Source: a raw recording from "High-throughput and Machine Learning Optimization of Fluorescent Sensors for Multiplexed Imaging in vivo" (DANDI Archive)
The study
A project to optimize genetically encoded calcium indicators. Neurons in primary visual cortex of living mice expressed one green (eGCaMP2+ or jGCaMP7s) or red (jRGECO1a or jRCaMP1b) sensor and were filmed by two-photon microscopy, during spontaneous activity (green) or drifting gratings (red).

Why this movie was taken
It is one of many recordings collected to assess how well the sensors report neuronal activity in vivo; it was not chosen for its content. Mouse C3, jRCaMP1b (red, brighter as calcium rises with firing), site 3, field 1; excitation 1100 nm; depth and scale not recorded. Left: fluorescence, gray, fixed contrast. Right: dF/F of the same field against each pixel's 25th percentile in this clip, black -3.8% to white +13.9%, with extra 2.5 px smoothing and a 3-frame running mean; fine flickering grain is noise. The clip is an excerpt (raw frames 893-2692 of 9640, 30 Hz), 12 raw frames averaged per frame, so 0.4 s per frame, 0-59.6 s. Averaging blurs fast events. Motion and bleaching are uncorrected. Grating times and directions are not in the file, so changes cannot be tied to a stimulus.

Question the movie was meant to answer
Does jRCaMP1b fluorescence change in this field during the grating session, and if so where, when and by how much?

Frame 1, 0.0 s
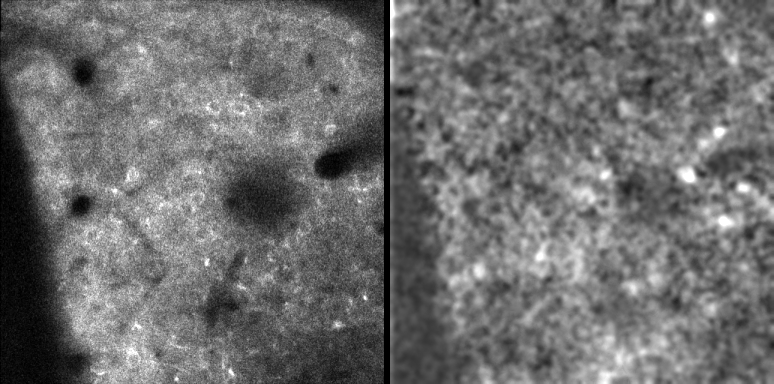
This is a patch of primary visual cortex in a living mouse, where jRCaMP1b fills a dense neuropil of dendrites and axons and also many neuronal cell bodies. The cell bodies appear as rings because the sensor is kept out of the nucleus; a bright row of them lies above the central shadow and fainter ones are scattered around and below it. Some bright spots and short strands between them are probably dendrites or axons. The sharp unlabelled holes are probably blood vessels, and the broad, soft dark patch near the centre may be the shadow of a vessel above. When a neuron fires, voltage-gated channels admit calcium, which binds the sensor and brightens it; jRCaMP1b is one of the slower red sensors, so it reports summed spiking. A published protocol for this sensor repeats 4 s of blank screen and 4 s of grating for 40 trials, 320 s in all (PMC4846379), which matches this recording's length; if it was used here, a grating is on screen as the clip opens.

At the start, activity looks local but present. Several compact patches, most of them beside the large vessel and the central shadow and some the size of cell bodies, sit near or above the top of the 13.9% scale, and the neuropil as a whole averages about 4-5% above baseline. Visually driven calcium could explain both; less-bleached early signal could add to the neuropil, and one frame cannot decide.

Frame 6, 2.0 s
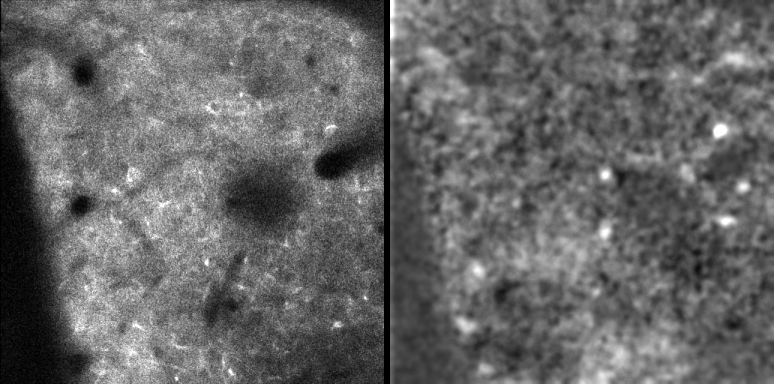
Individual neurons are active here on their own schedules while the neuropil stays raised and starts to ease. The clearest is a cell body against the upper flank of the large vessel, with a bright crescent along one edge: its whole body fills in and holds about 15-18% above its surroundings through 2.0 s, as sustained firing would do. Other bright patches match round, cell-sized outlines too. One between the central shadow and the large vessel fades mostly after 1.6 s, while one below the shadow's near flank emerges by 0.8 s and stays bright. A patch of neuropil beyond that cell brightens mildly from about 0.8 s, then eases. A short strand near the upper flank also appears from about 1.2 s, perhaps a dendrite or axon filling with calcium, though a change in a vessel's shadow could do this.

The tissue barely moves: the cell rings and the narrow oblique vessel below the shadow keep their positions and shapes. Rising and falling calcium in neighbouring neurons is therefore a better reading of these spots than a shifting focal plane, although a small depth shift cannot be ruled out for every one.

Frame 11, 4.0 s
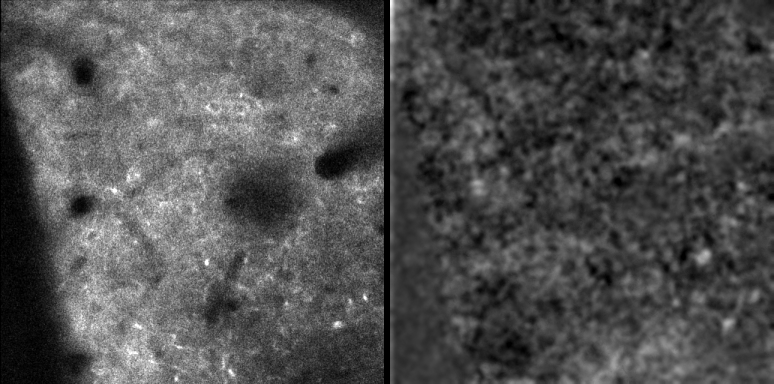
The active neurons and the neuropil fall quiet together. Cell bodies beside the large vessel and along the shadow's near flank fade from about 2.4-3.2 s and are back close to baseline by 4.0 s, while field-average neuropil drops from about 3% to 0.5%. This is how calcium should clear, through a slow sensor, once shared drive ends. If the published trial timing applies, the grating ends near 2.2 s, just before this decline. The narrow vessel and the cell rings do not change shape or place, so tissue leaving focus explains the joint fade poorly. Blood absorption could still add to the dimming: in other mouse cortex, drifting gratings dim even calcium-insensitive GFP seen by two-photon imaging (PMC12119086).

One neuron does the opposite. A ring-shaped cell body beyond and below the central shadow brightens by 3.2 s, about 16-19% above its surroundings through 3.6 s, as everything around it dims, then weakens by 4.0 s. Its outline brightens as a whole, which suits a local burst of calcium, perhaps a neuron excited when the grating disappears. A single event cannot establish that.

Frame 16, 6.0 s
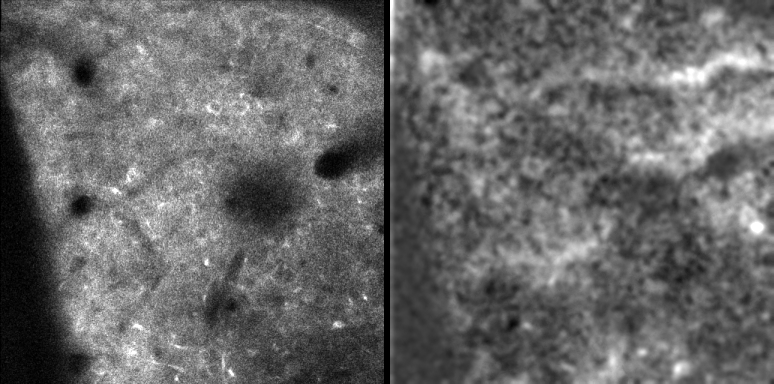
Signal rises across much of the neuropil, most strongly in two long, curved bands, and this looks more like a vascular change than a neural response. One band follows the edge of the central shadow and the flank of the large vessel: it starts by 4.4 s, brightens through 4.8-5.6 s and partly fades by 6.0 s. The other, nearer the upper flank, follows, with its strongest segment near the top of the 13.9% scale from 5.6 s. Between them some neuropil stays dim. Bundled dendrites or axons filling with calcium could give this gradual rise, but bands that hug vessel borders suit vessels above narrowing or shifting and letting more light through. The rise also begins during the expected blank screen, before a grating due near 6.2 s, so it is not a simple response to grating onset.

The cell rings and the narrow vessel keep their positions and outlines, so sideways movement or gross defocus is not the cause.

A compact site beyond the large vessel brightens from 5.2 s, saturates by 5.6 s and persists, about 20% above its surroundings and separate from the neuron that lit at 3.2 s. This is a good candidate for calcium entering a cell or dendrite.

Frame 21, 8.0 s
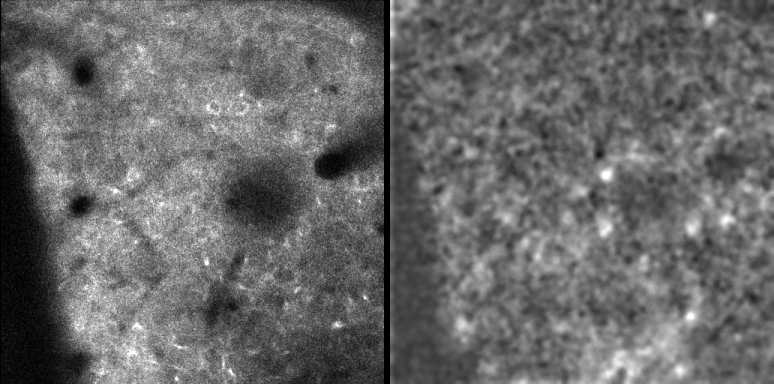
The two curved bands fade by 7.2 s, but the neuropil does not quiet: its average stays near 4%, and it climbs from about 3% to 5% toward the lower edge by 7.6 s. The signal has moved from vessel-hugging bands to a broad rise joined by individual neurons. If a grating came on near 6.2 s, as the published timing would place it, this is the sustained calcium expected when many axons and dendrites are driven together.

The saturated site beyond the large vessel gives way to a thin strand at 6.8 s, then fades, as a dendrite carrying calcium might look. From 6.8-7.2 s several cell-sized patches brighten around the central shadow. One on its near, upper flank reaches about 16% and one lies below that flank. On the far, lower side, a ring-shaped cell body switches on at 6.8 s and holds about 10-14% through 8.0 s, with a neighbour beside it also bright. The crescent-edged neuron beside the large vessel is active as well. Their staggered starts and ring-like outlines suit separate neurons responding, and the narrow vessel and cell rings stay unchanged, so displacement is the weaker explanation.

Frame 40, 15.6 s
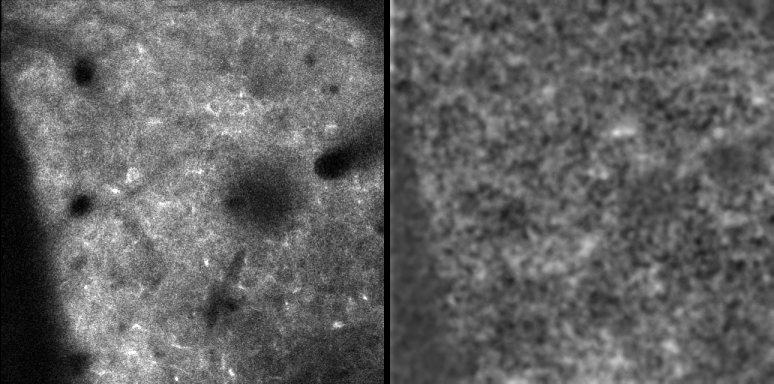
The neuropil's activity runs down and then switches back on. Its average slips from about 4% at 8.0 s to 1% by 11.6 s, bottoms near -1.4% at 12.8 s, and jumps to above 3% by 14.4 s. A slow fall and fast rise is what repeated visual drive would give: response fading during the grating, clearing in the blank, and a new response as the next grating starts, due near 14.2 s. Mouse V1 neuropil responds to drifting gratings more reliably than nearby cell bodies do (PMC5519560). Blood absorption could deepen the dip, which is shallowest at the lower edge; cell rings and vessels keep their places, so defocus fits poorly.

Neurons around the central shadow follow the same course. The ring on its far, lower side fades by 10.0 s, and the crescent-edged neuron beside the large vessel stays 10-12% up to 10.8 s, is quiet by 12.4 s and returns more weakly from about 14.4 s. The ring-shaped neuron beyond and below the shadow again does the reverse, brightening only at 11.6-12.0 s, just after the others begin to fall. A short strand below the bright row of cell bodies lights at 15.2-16.0 s, possibly a dendrite or axon taking up calcium.

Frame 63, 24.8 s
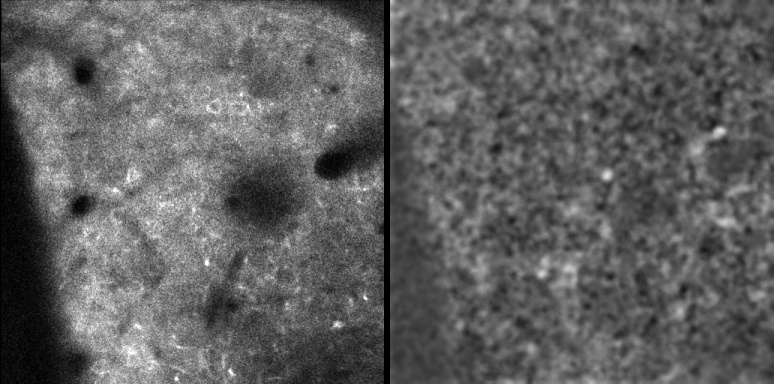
The neuropil repeats its cycle: raised and slowly declining to 18.8 s, down to about -0.6% at 20.0-20.4 s, then recovering to nearly 3% by 23.2 s, about 8 s after the previous recovery. A stimulus repeated every 8 s would give this spacing. The climb is slower this time and begins before the grating expected near 22.2 s, so not all of it need be visual; changing blood absorption could add to the dip and its recovery. The lower edge again dims least.

The ring-shaped neuron beyond and below the central shadow is bright during the dim phase, about 17-23% above its surroundings at 19.2-19.6 s and again 18% at 21.6 s, and quiet by 23.6 s. Its two earlier brightenings also came as the others were falling. This looks like a neuron that fires when the grating goes off, though rebound or spontaneous firing could do the same.

Two cells in the bright row and a strand near the lower edge brighten briefly in turn, the first cell at 21.2-21.6 s with the strand and the second at 22.4-22.8 s, perhaps spontaneous firing. From 23.2 s the crescent-edged neuron beside the large vessel holds about 8-10%, and a cell toward the lower edge rises at 22.8-24.8 s, as the neuropil is raised again.

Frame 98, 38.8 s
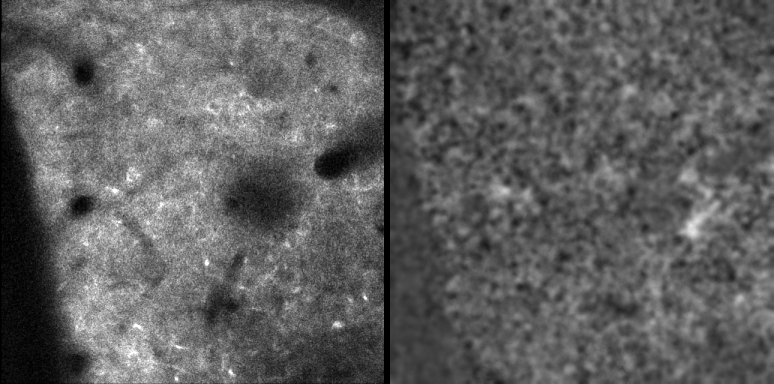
The neuropil goes through two more full cycles. It declines from 25 s to its lowest level so far, about -1.7% at 28.4-28.8 s, and stays there until 30.0 s. It is back at 3% by 31.2 s, falls again to -0.7% at 36.4 s, and has recovered to nearly 3% by 38.8 s. Both recoveries start close to the gratings expected near 30.2 and 38.2 s, which favours renewed visual drive. Blood absorption could still shape the slow declines; the cell rings and vessels stay in place.

The crescent-edged neuron beside the large vessel keeps step: active to 27.2 s, below baseline at 28-30 s, up to 15% at 32.8 s, and fading from 34 s. A cell body responding to each grating fits this better than a vessel uncovering it. The ring-shaped neuron beyond and below the central shadow again brightens as the rest fade, at 27.2-28.0 s and, more weakly, at 35.6-37.2 s, repeating its off-like behaviour.

At 38.8 s an oblique strand brightens between the central shadow and the large vessel, running to the ring on the shadow's far, lower side, which is itself rising. Calcium filling a dendrite as that neuron starts to fire is a reasonable reading.

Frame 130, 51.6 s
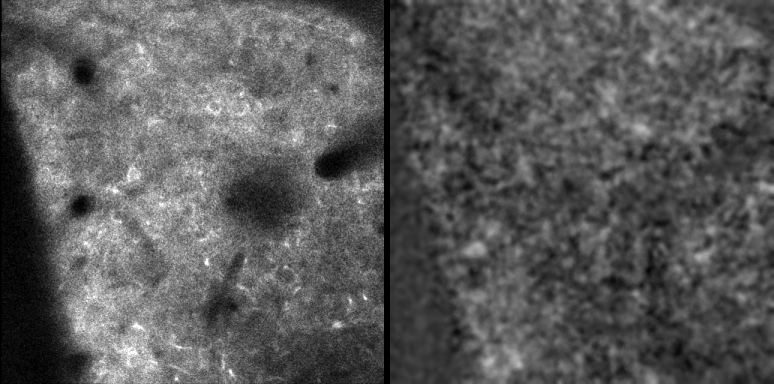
Single neurons now give clear, well-isolated calcium transients. The ring-shaped cell body on the central shadow's far, lower side jumps to about 17-19% above its surroundings at 39.2-39.6 s, holds to 40.8 s and is nearly back by 42 s; it was last this active at 6.8-9.2 s. Selective firing to one grating direction could make a neuron skip most trials like this, but the directions are unknown. Later, a cell-sized patch between the small round vessel and the shadow appears at 47.2 s, peaks near 20% at 48.8 s and fades over the next 2 s. One bright ring above the shadow rises to about 10% from 47.2 s and decays slowly. Each keeps its outline, and the tissue does not move measurably. Both on times follow gratings expected near 38.2 and 46.2 s.

The crescent-edged neuron is active at 39.2-42.8 s but only weakly at 47 s, so its response is shrinking or varies with direction.

Between these, the neuropil falls to about -2.1% at 44.8 s, its lowest so far, and recovers by 47.2 s. The neuron that brightens in the dim phase does so again at 43.2-44.0 s, and once more at 51.6 s, where its ring shows below the shadow. That late appearance is probably its own calcium rather than a change in depth.

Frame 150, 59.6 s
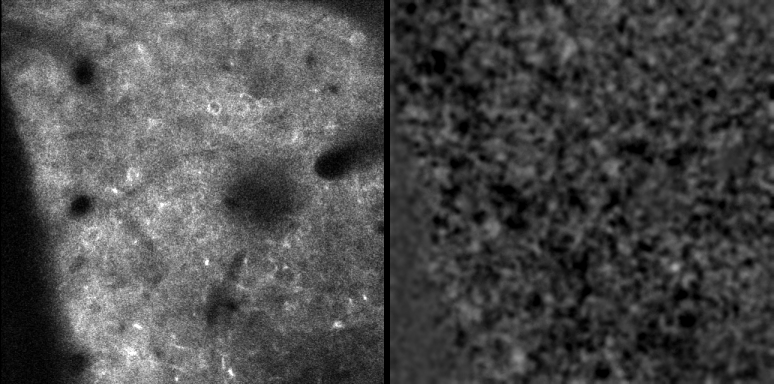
Two neurons on the far, lower side of the central shadow fire in opposite halves of the cycle. The first, the ring that brightens when the rest go dim, rises from 51.6 s, reaches about 18% at 53.6 s while surrounding neuropil sits near -0.8%, and is quiet by 54.8 s. It also starts to rise in the last frame, as the field dims once more. It has now brightened in every dim phase, which makes an off-like response the best reading, though it may simply be inhibited while gratings are shown. The second, a ring nearer the lower edge, switches on at 54.4 s, reaches about 20% at 54.8-56.0 s, decays gradually through 57.6 s and is gone by 58.4 s. That is a prolonged calcium rise beginning with the grating expected near 54.2 s and ending with it. Its earlier, smaller rises at 22.8-24.8 and 47.2 s also fell within expected grating periods.

The crescent-edged neuron gives a modest response of 4-7% over the same period. The neuropil is low at 52.8-53.6 s, rises to about 2.4% by 55.2 s, then falls to about -0.4% at 58.8 s, with the rings and vessels in place. Successive recoveries have come about 8 s apart since 14 s, as repeated trials would produce, and each has a fast rise and a slow decline.

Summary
This patch of mouse V1 contains dense neuropil and many ring-shaped cell bodies, all carrying jRCaMP1b. The whole field cycles about every 8 s: neuropil rises quickly, declines slowly and bottoms out before the next rise. Low points fall near 4, 13, 20, 28-30, 36-37, 45, 53 and 59 s. Individual neurons follow this cycle. A crescent-edged neuron beside the large vessel is active in every raised phase, several others around the central shadow join in some, and one ring-shaped neuron beyond and below the shadow brightens only as the field dims. Cell rings and vessels keep their positions and outlines to within the noise, so tissue movement explains little of this. The curved bands at 4.4-6.8 s are different: they follow vessel borders and are probably vascular.

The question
Yes. Field-average dF/F swings from about +2 to +4% in raised phases to between +0.5 and -2% in the dips. Single cell bodies rise about 10-22% above their surroundings: the crescent-edged neuron most strongly at 0-3.2 s and again each cycle, the ring at the shadow's far, lower edge at 6.8-9.2 and 39.2-41 s, a cell-sized patch near the small round vessel at 47.2-50 s, and a ring toward the lower edge at 54.4-57.6 s. The grating times are not in the file, but the evidence points to visual drive. Four other fields of the same mouse, recorded separately with this sensor, cycle at 8 s and rise at nearly the same point of the session clock, which a free-running vascular rhythm would not do. A published protocol for this sensor uses 4 s blank then 4 s grating, 40 trials in 320 s (PMC4846379), and the recording is 321 s long. With that timing, most neuropil rises fall within about 1 s of grating onset, though those at 4.4-6 and 21-22 s come early. Direction tuning cannot be tested here.

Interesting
1. The neuropil cycle is probably the summed visual response of many axons and dendrites; V1 neuropil responds reliably to gratings in other work (PMC5519560). Blood absorption may contribute, since gratings dim calcium-insensitive GFP in mouse V1 (PMC12119086), but that effect has the wrong sign for the fast rise at onset. A calcium-insensitive red protein under the same gratings would separate the two; stray monitor light could be checked with the laser off.

2. The ring-shaped neuron beyond and below the shadow brightens about 1 s after each expected grating offset, in all eight cycles. It may be an off-responsive neuron, or one inhibited during gratings that rebounds. I am fairly sure of the timing and less sure of the cause. Longer and variable grating durations would test it: an off response should follow the end of each.

3. Neurons differ in how often they respond. The crescent-edged cell answers nearly every trial with shrinking size, while the ring at the shadow's far, lower edge gives two strong events about 32 s apart. Direction selectivity could explain the skipping, and adaptation or bleaching the shrinkage. Sorting all 40 trials by direction would decide.

